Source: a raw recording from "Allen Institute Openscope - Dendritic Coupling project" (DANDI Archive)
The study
Awake, head-fixed mice free to run on a wheel are habituated to Gabor-patch sequences and natural movies, whose patterns are violated in later sessions. A dual-beam two-photon mesoscope records two depths of visual cortex at once, to ask whether coupling between apical dendrites and somata depends on how well visual input matches predictions.

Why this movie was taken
It is one recording of many, not chosen for what it shows, from a session without violations. Male mouse 690226 (Cux2-CreERT2;Camk2a-tTA;Ai93, 143 days old), anteromedial visual area; GCaMP6f in layer 2/3 pyramidal neurons, brighter when calcium rises with activity. Left: nominal depth 51 µm, aimed at apical dendrites (may include upper somata). Right: 166 µm, aimed at cell bodies. A bright cell can ghost at the same spot in the other panel (crosstalk). Blank screen 0 to 9.8 s; then Gabor sequences ('fixed' block; four 0.3 s images, 0.3 s blank, every 1.5 s) to 50.1 s. Mean running speed is listed as 0 throughout. 160 frames, each averaging three raw frames (about 0.32 s), so faster changes are blurred. Motion-corrected and denoised by the authors; fixed contrast, set separately per panel. Scale not recorded; orientation may be rotated or mirrored.

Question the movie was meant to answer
Which structures in each plane change brightness, when relative to the blank screen and Gabor sequences, and is activity related between the two depths?

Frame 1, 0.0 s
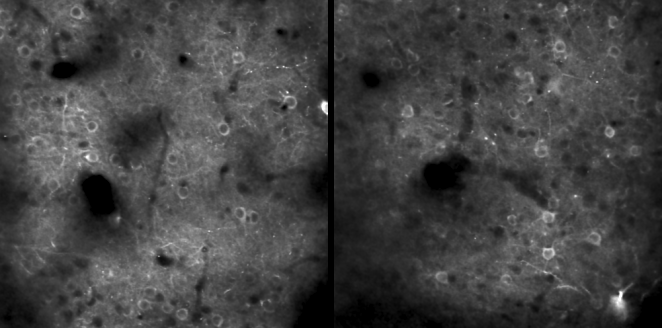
Layer 2/3 pyramidal neurons of the anteromedial visual area are sampled here at two levels of their own circuit. Their somata integrate synaptic drive and fire, while their apical dendrites climb toward layer 1, where long-range feedback and local inhibition arrive. Spikes open voltage-gated calcium channels, and dendritic calcium can also enter through NMDA receptors, so GCaMP6f reports both indirectly and slowly. The experiment asks whether the two compartments are active together, here during a sequence that is not violated.

At this moment the screen is blank and the mouse is listed as still, so any activity would be spontaneous. Most labelled somata are dim rings, because the indicator fills cytoplasm but is largely excluded from the nucleus. Such rings also appear in the shallow plane, so it holds upper layer 2/3 cell bodies as well as a mesh of fine neurites. In the deeper plane one soma seems to give off a thin process, probably a dendrite. Blood vessels exclude the indicator and leave dark gaps; small dark rounds are probably unlabelled cells. One deep cell with radiating processes is very bright, either active or loaded with indicator; a single frame cannot separate these, so this is only a baseline.

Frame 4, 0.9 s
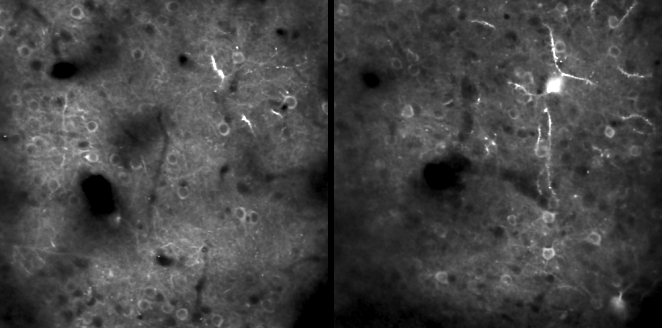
One deep pyramidal neuron has just fired, probably in a spontaneous burst, since the screen is blank. Its soma and proximal dendrites were faint, rose slightly at 0.6 s and flared by 0.9 s, together with knobbly, probably spiny, dendrite segments around it. Such widespread calcium entry fits spikes backpropagating into the dendrites, although synaptic NMDA-receptor input could contribute, and frames of about 0.3 s cannot show where the rise began.

In the shallow plane, a few dendrite segments near the position above this cell brighten in step. Their shapes do not simply copy the deep branches, so they are probably its apical branches rather than ghosts, but the connection between the planes is not imaged. Most neighbouring somata stay steady, so this event is sparse.

The very bright cell noted at baseline fades with its processes, as does a bright body at the edge of the shallow plane. That resolves the earlier uncertainty: the deep cell was at least partly active, and its calcium is now being cleared.

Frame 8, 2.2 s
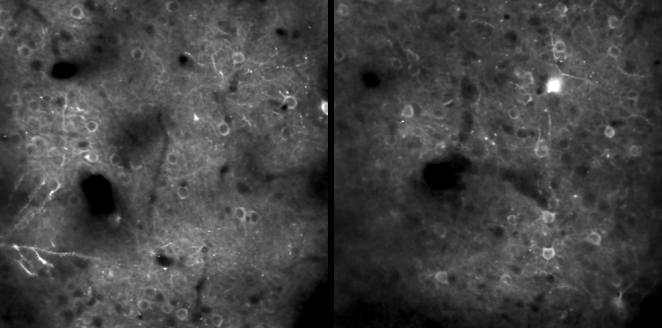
The deep neuron's burst is ending, and its dendrites lose their calcium signal before its soma does. The branches stay bright to 1.3 s and are mostly dim by 1.6 s, while the soma is still near the display limit at 2.2 s, which may hide part of its decline. Thin dendrites have more membrane per volume, so pumps and exchangers probably clear their calcium faster. The shallow branches above it fade on the same schedule, strengthening the case that they belong to this cell.

By 2.2 s a separate set of shallow dendrites has lit up within about one frame: a long process with side branches and a neighbouring cluster, faintly visible before. Several branches rising together suggests one neuron's spikes or a widespread dendritic event, but no deep soma brightens with them. Their parent may lie outside the field or between planes, so dendrite-only activity remains unproven. A soma at the opposite shallow edge rises again from 1.9 s. All this occurs without a stimulus.

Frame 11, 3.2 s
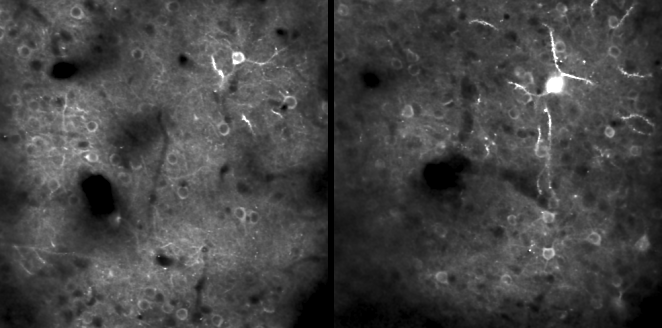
The same deep pyramidal neuron fires again before its soma has cleared the first burst's calcium. Its dendrites, mostly dim at 2.2 s, rise slightly by 2.5 s, clearly by 2.8 s, and flare at 3.2 s. Knobbly segments well away from the soma join in, probably the same spiny arbor passing through the focal plane. Such a stepwise build-up fits several spikes adding calcium faster than it is removed; the soma is at the display limit and cannot show this.

Shallow branches above the cell rise on the same schedule, a second pairing that supports one neuron spanning both depths. A shallow ring-shaped soma beside them brightens only at 3.2 s. It lies offset from the deep soma, so it is probably a second neuron rather than a ghost; shared input or coincidence could explain the timing.

The earlier shallow dendrites fall mostly by 2.8 s, and the edge soma also dims, so activity has passed between cells with the screen still blank.

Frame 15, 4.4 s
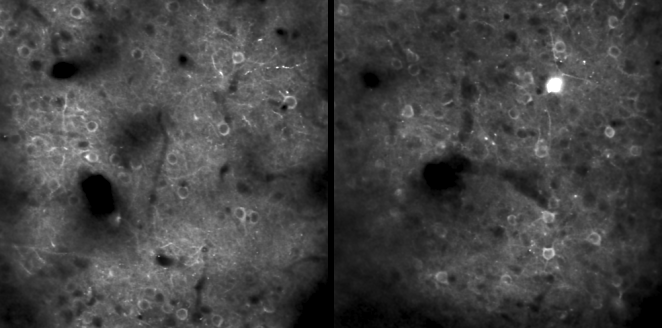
The deep neuron's second burst has ended, and its dendrites again clear calcium before the soma. Their signal drops sharply between 3.2 and 3.5 s, then slowly, leaving only faint traces of the main branches at 4.4 s. The steep early fall suggests that spiking stopped soon after the peak, letting pumps, exchangers and diffusion outpace new entry. The soma stays at the display limit, so its decline is hidden.

Most shallow branches near this cell fade over the same interval, repeating the paired decay. The neighbouring shallow soma is still bright at 3.5 s and dims by 3.8 s. At its peak one branch seemed to join it, so not every shallow branch there need belong to the deep cell.

Beyond that soma, a thin beaded neurite stands out from 3.8 s and is clear at 4.4 s, as the others fade. It is probably a spiny dendrite or a bouton-bearing axon of another neuron; no soma visibly brightens with it. The screen is still blank, so spontaneous activity remains sparse and staggered.

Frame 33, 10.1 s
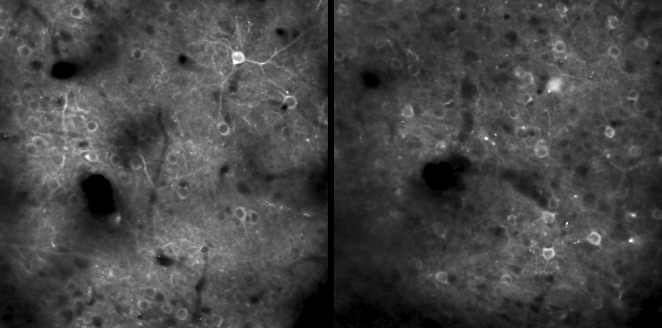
The deep neuron fires a third burst before the Gabors begin, and then a separate shallow neuron becomes active close to their onset. The deep soma, no longer at the display limit by 6.3 s, is still clearing calcium when it and its knobbly dendrites begin to rise at 6.9 s and flare at 7.2 s. The dendrites are dim again by 7.6 s, while the soma fades until 10.1 s, confirming slower somatic clearance. It still lacks a dark nucleus. Its blurred edge suggests that the soma lies partly out of focus, which could hide the nucleus; indicator inside the nucleus is the other possibility.

Shallow branches brighten with this burst, a third pairing, while the shallow soma beside them stays dim. By 10.1 s that soma lights up with its own radiating dendrites as the deep cell fades, strongly supporting two neurons with intermingled arbors.

Three other deep somata brighten in turn, at 7.6–7.9, 9.1 and 10.1 s, the first two before any stimulus. Around 10.1 s separate neurites also brighten in both planes. The Gabors may have driven some of this, but spontaneous activity could look the same; repeated responses would be needed to tell.

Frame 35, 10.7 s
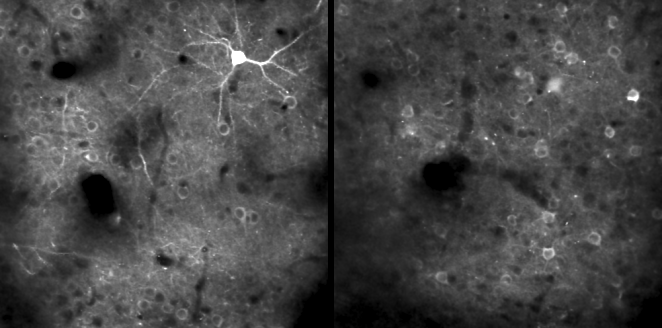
The shallow neuron that lit up at 10.1 s now fires strongly enough to load its whole visible arbor with calcium. Its soma reaches the display limit by 10.4 s and stays there at 10.7 s, while its radiating dendrites brighten together out to thin, knobbly branches. This fits a burst backpropagating through a superficial pyramidal cell, though synaptic NMDA-receptor input may add calcium. A small body now visible at the matching deep position is probably a crosstalk ghost, not a deep partner.

The earlier deep bursting neuron keeps fading, so the two cells are active at different times. Another deep soma begins to brighten at 10.4 s and is brighter at 10.7 s, while the deep soma that rose at 10.1 s has already dimmed. Separate shallow dendrites also strengthen, one long segment by 10.4 s and a branching cluster at 10.7 s, with no identifiable parent soma. The first Gabor sequence may be recruiting these cells, but one coincidence cannot show that.

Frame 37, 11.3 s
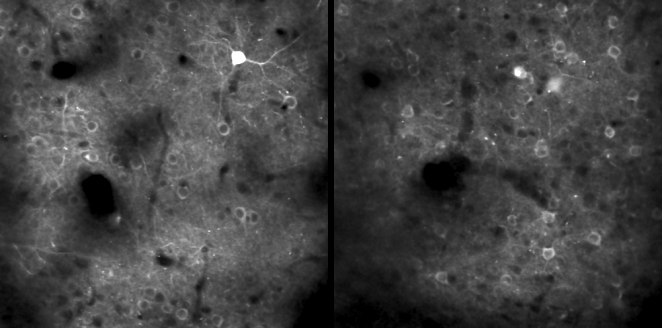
The shallow neuron's burst is ending, and its thin dendrites clear calcium before its soma, as in the deep burster. The arbor is still bright at 11.0 s, but by 11.3 s the thin branches are mostly dim and only proximal dendrites stand out. The soma remains at the display limit, which hides its own decline. The body at the matching deep position is a ring that peaks at 11.0 s and loses about half its signal by 11.3 s. If it is a crosstalk copy of the soma, as its position and timing suggest, somatic calcium is already falling too, more slowly than in thin branches but about as fast as in the thick proximal dendrite.

Activity also shifts between two deep somata. One drops from bright to near its resting ring between 10.7 and 11.0 s, which suggests few spikes and little calcium to remove. Another, well separated from it, rises at 11.0 s and further by 11.3 s. Most of the separate neurites in both planes fade.

The first sequence ends near 11.0 s, so image offset could contribute, but spontaneous bursts here ended similarly, and one sequence cannot distinguish them.

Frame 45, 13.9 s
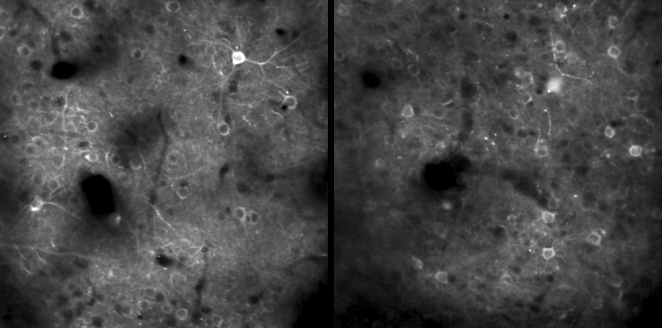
The deep burster fires a fourth time, at 11.7 s, and a weaker fifth rise reaches its dendrites at 13.9 s. Each time its knobbly deep branches brighten together with nearby shallow ones, as in earlier bursts, so the two depths stay coupled during the Gabors. The neighbouring superficial neuron does not join in: its soma comes off the display limit and shows its dark nucleus again, meaning its calcium is still clearing.

By 12.3 s a long branched shallow dendrite and a neighbouring cluster flare, then largely fade by 12.9 s. They resemble the group active at 2.2 s on the blank screen, again with no matching deep soma, so their parent probably lies outside the imaged planes. A shallow soma with one process then lights up by 13.6 s, and another deep soma by 13.9 s.

The burster's two events fall early in the second sequence and late in the third, and the superficial neuron does not repeat its burst, so consistent locking to the Gabors is not evident.

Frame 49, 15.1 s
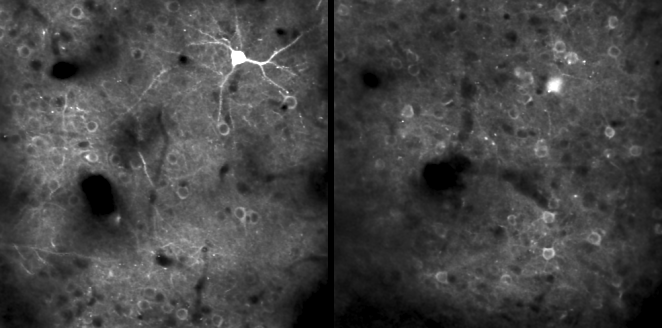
The deep burster completes its fifth burst, and then the superficial neuron fires again. The rise seen at 13.9 s was only the start: by 14.2 s the deep soma reaches the display limit and its spiny dendrites flare, along with short shallow segments. Both sets of branches drop sharply by 14.5 s while the soma stays bright, repeating the paired decay expected of one neuron crossing both planes.

The superficial neuron still shows its dark nucleus at 14.5 s, then loads its soma and dendrites with calcium by 14.8 s and further by 15.1 s. The body at its matching deep position brightens again, supporting crosstalk. A separate shallow dendrite segment, and by 15.1 s a longer thin process, also light up; they could be distal branches of this neuron or belong to others.

Both superficial bursts began within roughly half a second of a sequence onset, but it skipped two intervening sequences, so any visual drive looks unreliable and chance remains possible. Its bursts remain offset from the deep cell's.

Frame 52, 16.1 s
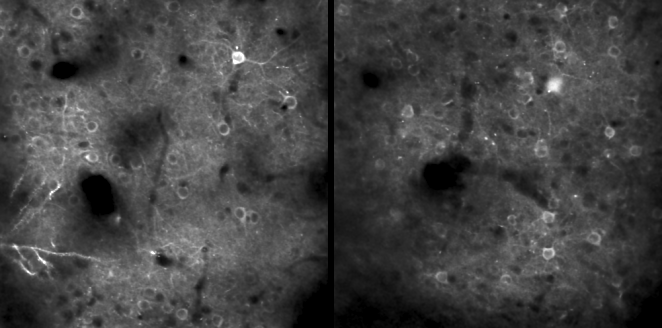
The superficial neuron's second burst ends, and the long branched shallow dendrite and its neighbouring cluster become active again. The superficial cell's thin branches fade sharply by 15.4 s, while its soma comes off the display limit only by 15.8 s, so dendritic calcium again clears first. The separate segment and thin process seen at 15.1 s fade on the same schedule, making them more plausible as its distal branches. The body at the matching deep position also dims, as crosstalk would.

The dendrite group, dim at 15.4 s apart from a small spot near one branch, flares together at 15.8 s and remains bright at 16.1 s. The same grouping on the blank screen and around 12.3 s favours one parent neuron, or jointly driven neurons, over independent local events; no deep soma rises with it. This flare falls near a sequence onset, but the previous one came late in a sequence, so locking remains unsupported. The deep burster simply keeps clearing somatic calcium.

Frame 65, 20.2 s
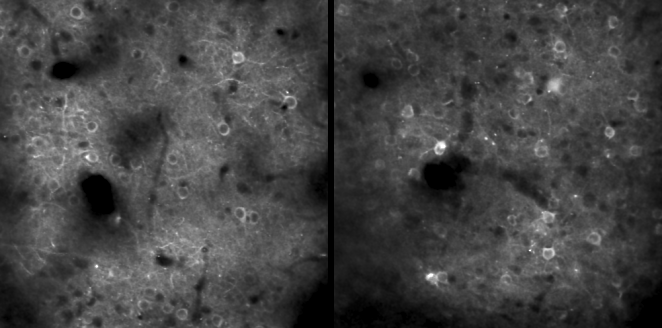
The superficial neuron bursts a third time, again just after the deep burster. The deep soma and its branches flare at 18.6 s with short shallow segments above, then the branches are near rest by 19.2 s, repeating the coupling between depths. The superficial soma brightens with a proximal dendrite at 19.2–19.5 s and is near rest by 20.2 s; most of its thin branches barely respond, so this burst probably had few spikes. It also made a small rise at 17.3 s, mostly confined to the soma.

The three superficial bursts since Gabor onset began early in a sequence, roughly every third one. That would fit intermittent visual drive, although the smaller 17.3 s event breaks the spacing and a slow spontaneous rhythm could match by chance.

The dendrite group brightens further to 17.0 s and is mostly dim by 18.3 s. A shallow soma with one long process lights up then without reviving the group, so it is probably not their parent. Between 17.0 and 17.7 s nearly aligned spots brighten in both planes, the deep one with a thin process; one neurite crossing both depths is plausible. Other deep somata fire briefly, one by 17.3 s and two by 20.2 s, so activity remains sparse and staggered.

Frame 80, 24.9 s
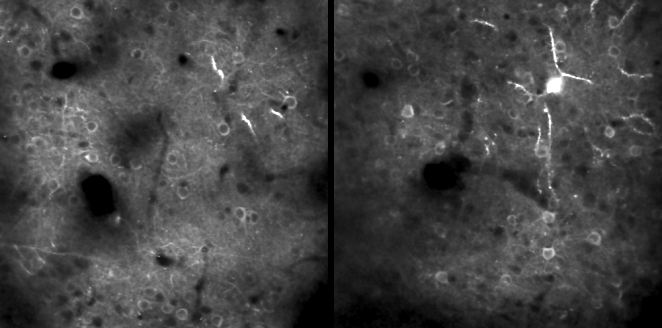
The deep burster fires again after its longest pause so far, and the two depths recruit together once more. Its soma kept clearing calcium to 24.3 s; soma, branches and shallow segments then begin to rise together by 24.6 s, and by 24.9 s the soma and wide spiny arbor are brightly loaded, with three short shallow segments above. These segments do not copy the deep branches, so crosstalk is unlikely and apical branches remain the best explanation. The rise starts before or right at the sequence onset near 24.8 s, too early for a visual response to it, so spontaneous firing is likelier.

The superficial neuron stays near rest, with no comparable fourth burst by 24.9 s, which weakens the impression of firing every third sequence. The recurring shallow dendrite group flares at 21.7–22.1 s, fades by 23.3 s and rises more weakly at 24.0 s, again without a matching deep soma; other shallow dendrites around the superficial neuron light up at 24.0 s while its soma stays at rest. One deep soma lights up briefly at 20.5 s and another at 24.3 s. The soma beside the large vessel stays raised through repeated small rises until 23.0 s and is near rest by 24.9 s, so activity stays sparse.

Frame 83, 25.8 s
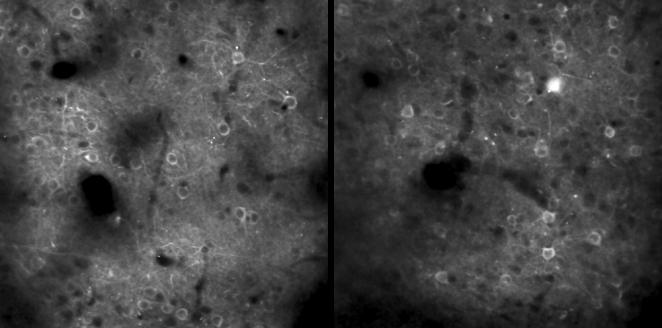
The deep burster stops firing, and the superficial neuron becomes weakly active in its wake. The deep cell's spiny branches and the shallow segments paired with them fall together by 25.2 s and are mostly gone by 25.5 s. Only two thin proximal dendrites remain faintly loaded, while the soma stays close to the display limit. This repeats faster dendritic clearance and the coupling between depths.

The superficial soma and its fine radiating dendrites are barely raised at 25.5 s and clearer at 25.8 s, though well below their earlier peaks, so few spikes have probably occurred so far. This event starts around the middle of a sequence, four sequences after the third burst rather than three, so neither the phase nor the spacing repeats. It trails the deep burst's first rise by about 1 s, longer than the roughly 0.6 s of the previous two. Either delay is far too slow for a direct synapse, so shared or network drive is likelier, or chance.

Another shallow soma brightens by 25.5 s, while the recurring dendrite group fades.

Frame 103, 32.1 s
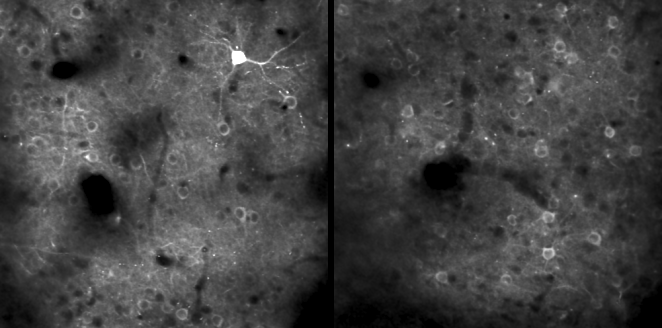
The superficial neuron fires two strong bursts, at 27.1 and 31.8 s, both without the deep cell. Its weak rise at 25.8 s persists, then within one frame of 26.8 s the soma reaches the display limit and calcium fills the radiating dendrites, which dim by 27.7 s. The soma and proximal dendrites rise modestly again near 28.7 and 30.3 s, which fits a few repeated spikes. At 31.8 s the whole arbor loads again out to knobbly branches, and by 32.1 s the thin branches are already fading while the soma stays at the limit. The body at the matching deep position brightens slightly with the first burst and clearly with the second, as crosstalk would. The separate thin process that lit up with earlier bursts joins the second but not the first, so it may belong to another cell or be recruited independently.

The deep burster just fades from 25.8 s onward, with no flare in its dendrites. That breaks the pattern of superficial bursts trailing deep ones, so obligatory coupling between these two neurons is unlikely. Both superficial bursts begin in the second half of a sequence, which weakens the idea of onset-locked drive.

The recurring shallow dendrite group flares at 29.6 s and has mostly faded by 31.2 s. A shallow soma and a deep soma beside the large vessel are then bright, but near rest by 32.1 s.

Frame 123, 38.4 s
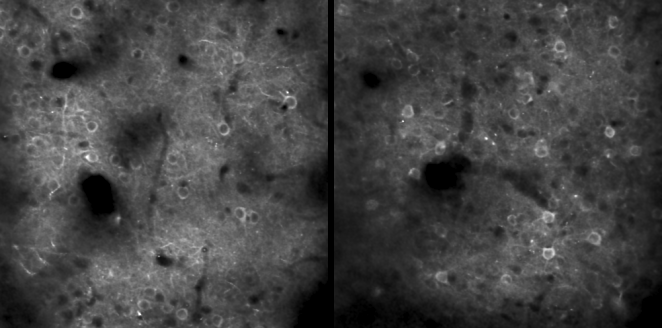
A second deep neuron, the cell near the corner that was bright when the recording began, bursts at 34.0–34.4 s, and both depths again recruit together. Its soma and branching, spiny dendrites flare with several short shallow segments near the same place that do not copy the deep branches, so they are probably its own apical branches. The dendrites and shallow segments drop together by 34.7 s, while the soma fades over about 3 s. This shows in a second cell the fast dendritic, slow somatic clearance and the coupling between planes. The earlier deep burster stays at rest.

The superficial neuron clears its burst by 34.4 s, then has a smaller event at 36.2 s. A deep soma above the large vessel peaks at 35.9 s and another deep soma at 36.2 s, and all three are near rest by 37.5 s. Shared input during a sequence could explain this, but one coincidence is weak evidence.

At 33.1 s the thin process that often lights up with the superficial neuron brightens alone, while that neuron's soma and other branches keep fading. It may therefore belong to another cell, or be a branch with local calcium entry. At 37.5–37.8 s several shallow dendrites near the superficial neuron light up while its soma stays near rest; some resemble those active at 18.3 and 24.0 s, which favours another neuron. The recurring dendrite group brightens weakly at 38.4 s.

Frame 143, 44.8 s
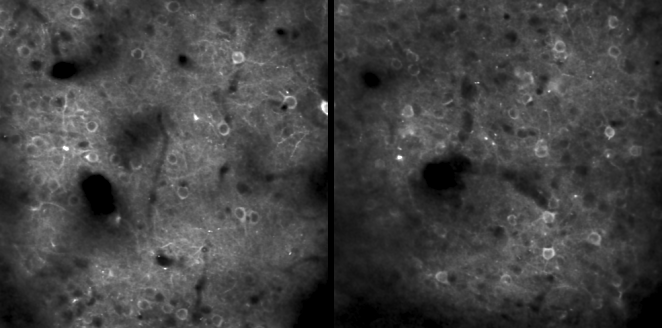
The superficial pyramidal neuron followed earlier, recognisable by its soma and branching arbor, bursts again between 40.0 and 40.7 s, filling soma and dendrites with calcium. The fine branches are mostly dim by 41.6 s while the soma and one proximal dendrite stay raised, so thin dendrites again clear first. A smaller rise in both at 43.8 s suggests a few more spikes. The matching deep position rises only slightly, as a crosstalk copy of a more modest burst would.

A beaded neurite nearby flares at 39.4 s and dims during the burst, so it probably belongs to another cell, perhaps a bouton-bearing axon. Other somata take short turns: one deep soma at 39.4 s, the deep one above the large vessel weakly at 40.3 s, a lower deep one at 41.0 s, a shallow one at 42.6–42.9 s and the shallow edge soma by 44.8 s.

At 44.8 s the nearly aligned spots seen near 17.3 s brighten again in both planes. Their slight offset argues against a simple ghost; one neurite crossing both depths is plausible, and the pairing has now recurred. The deep burster makes only a small somatic rise at 42.6 s without a flare in its branches, and no common response of individual cells to the Gabors is evident.

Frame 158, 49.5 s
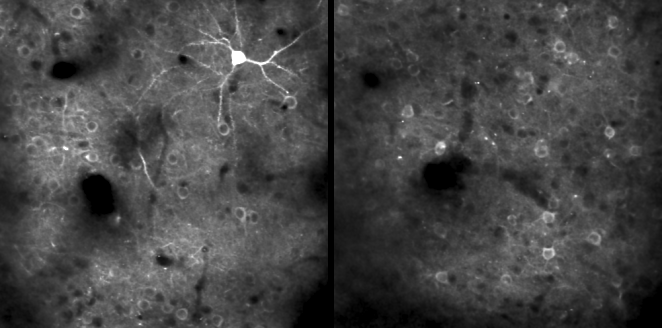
The superficial neuron, whose last strong burst was at 40.7 s, fires again about as strongly as in its first bursts. Its soma is still a ring with a dark nucleus at 48.5 s, begins to rise at 49.2 s, and by 49.5 s is at the display limit while calcium fills its branches out to fine, knobbly ends. Such whole-arbor loading fits backpropagating spikes, and the body at the matching deep position begins to brighten as crosstalk would. A sequence begins near 48.8 s, so visual drive is possible, but many earlier sequences passed without this response.

At 47.9 s, nearby dendrite segments flare and fade by 48.5 s while that soma stays at rest. They partly match the dendrites active at 18.3, 24.0 and 37.8 s, so they probably belong to another neuron whose soma is not seen.

The nearly aligned spots in the two planes dim together after 45.1 s and brighten again at 48.5–48.9 s, strengthening the case for one neurite crossing both depths, though crosstalk remains possible. Other cells take turns: the deep corner neuron rises briefly at 45.1 s, a shallow soma with one process peaks at 45.4 s and more strongly at 46.6 s, a second deep soma at the opposite corner follows at 47.9–48.2 s, and the deep soma above the large vessel peaks at 49.2 s.

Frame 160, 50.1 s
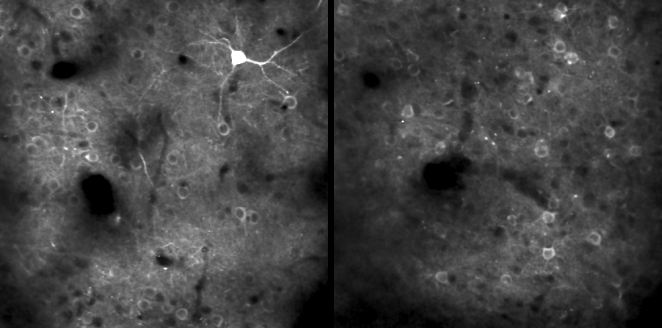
The superficial neuron's burst is ending, and its thin dendrites again lose calcium before the soma. Its arbor is still bright at 49.8 s, but by 50.1 s the distal, knobbly branches are much dimmer, while the soma stays at the display limit and the thickest proximal dendrite remains loaded. The ring at the matching deep position, probably a crosstalk copy of the soma, peaks at 49.8 s and keeps about three quarters of its signal at 50.1 s, when thin branches keep only about a third. This fits spiking that has slowed or stopped, with faster clearance in thin branches. A separate shallow segment beyond the arbor dims more gradually over the same interval; it could be a distal branch or another cell's dendrite.

The nearly aligned spots in the two planes dim together once more, a repeated pairing that fits one neurite crossing both depths without excluding crosstalk. In the deeper plane, the soma above the large vessel drops back by 49.8 s as another, separate from the ring, brightens by 50.1 s. Activity therefore still passes between individual cells late in the Gabor block, without a visible population-wide response.

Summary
Layer 2/3 pyramidal neurons integrate inputs along their dendrites, and spikes raise calcium that GCaMP6f reports slowly. Here activity was sparse and staggered. One deep neuron burst at 0.9, 3.2 and 7.2 s on the blank screen, then near 11.7, 14.2, 18.6 and 24.9 s during Gabors, and not strongly again. Its spiny branches and nearby shallow segments repeatedly brightened together. A second deep neuron, bright at the start, burst at 34.0–34.4 s with its own shallow segments. A superficial neuron rose modestly at 3.2 s, burst strongly near 10.4, 15.1, 27.1, 31.8, 40.7 and 49.5 s, and had weaker events between. Thin dendrites lost signal before somata, consistent with their larger membrane-to-volume ratio and with slower somatic signals reported in layer 5 of visual cortex [PMC6974354]; in the superficial cell the display limit exaggerates the lag. Other somata, and a recurring shallow dendrite group, took brief turns.

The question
The movie answers partly. Somata and dendrites changed brightness in both planes, on the blank screen and during Gabors. The superficial neuron's bursts began at varied points in sequences, many sequences passed without one, and two deep bursts (18.6 and 24.6 s) started before or right at a sequence onset. No consistent locking of these cells was seen. Quiet shallow tissue, averaged together, rose by about 0.3% in the third and fourth images of each sequence, more than expected by chance (p about 0.006); the deep plane showed no clear effect. This may be a weak neuropil response and needs more sequences.

The depths were related for two deep neurons: shallow segments rose and fell with the burster in all seven bursts, and with the second cell at 34.0–34.7 s. One neuron crossing both planes is likely in each case, but the connection was not imaged. The deep body brightening with the superficial soma is probably crosstalk, so it is not evidence of coupling.

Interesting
1. The deep burster's soma lacked a dark nucleus, stayed bright for seconds, and went quiet after 24.9 s apart from a small rise at 42.6 s. Its blurred outline suggests a soma partly out of focus; nuclear indicator, which has been linked to impaired neurons [PMC9699699], is the alternative. I am confident of the appearance, unsure of the cause. A focal stack and a nuclear marker would decide.

2. A shallow dendrite group recurred with the same shape near 2.2, 12.3, 15.8–17.0, 21.7–22.1, 24.0 and 29.6 s, and weakly at 38.5 and 45.7 s, without a matching soma. A thin process that often fired with the superficial neuron stayed dark at 27.1 s and lit alone at 33.1 s. These could be arbors of unseen neurons or branch-restricted activity; in layer 5 of visual cortex only 1.4% of tuft events lacked a somatic event [PMC6974354], which favours unseen parents. Recurrence is well supported, dendritic independence unproven. A volume stack with tracing, then simultaneous imaging of the parent soma, would decide.

3. The superficial neuron followed the deep burster by about 0.6 s near 14.2 and 18.6 s and weakly by about 1 s near 24.6 s, but burst alone at 27.1, 31.8, 40.7 and 49.5 s. Shared network drive is possible, chance equally so; confidence is low. Longer, faster recordings, shuffled event times and single-cell stimulation would test it.

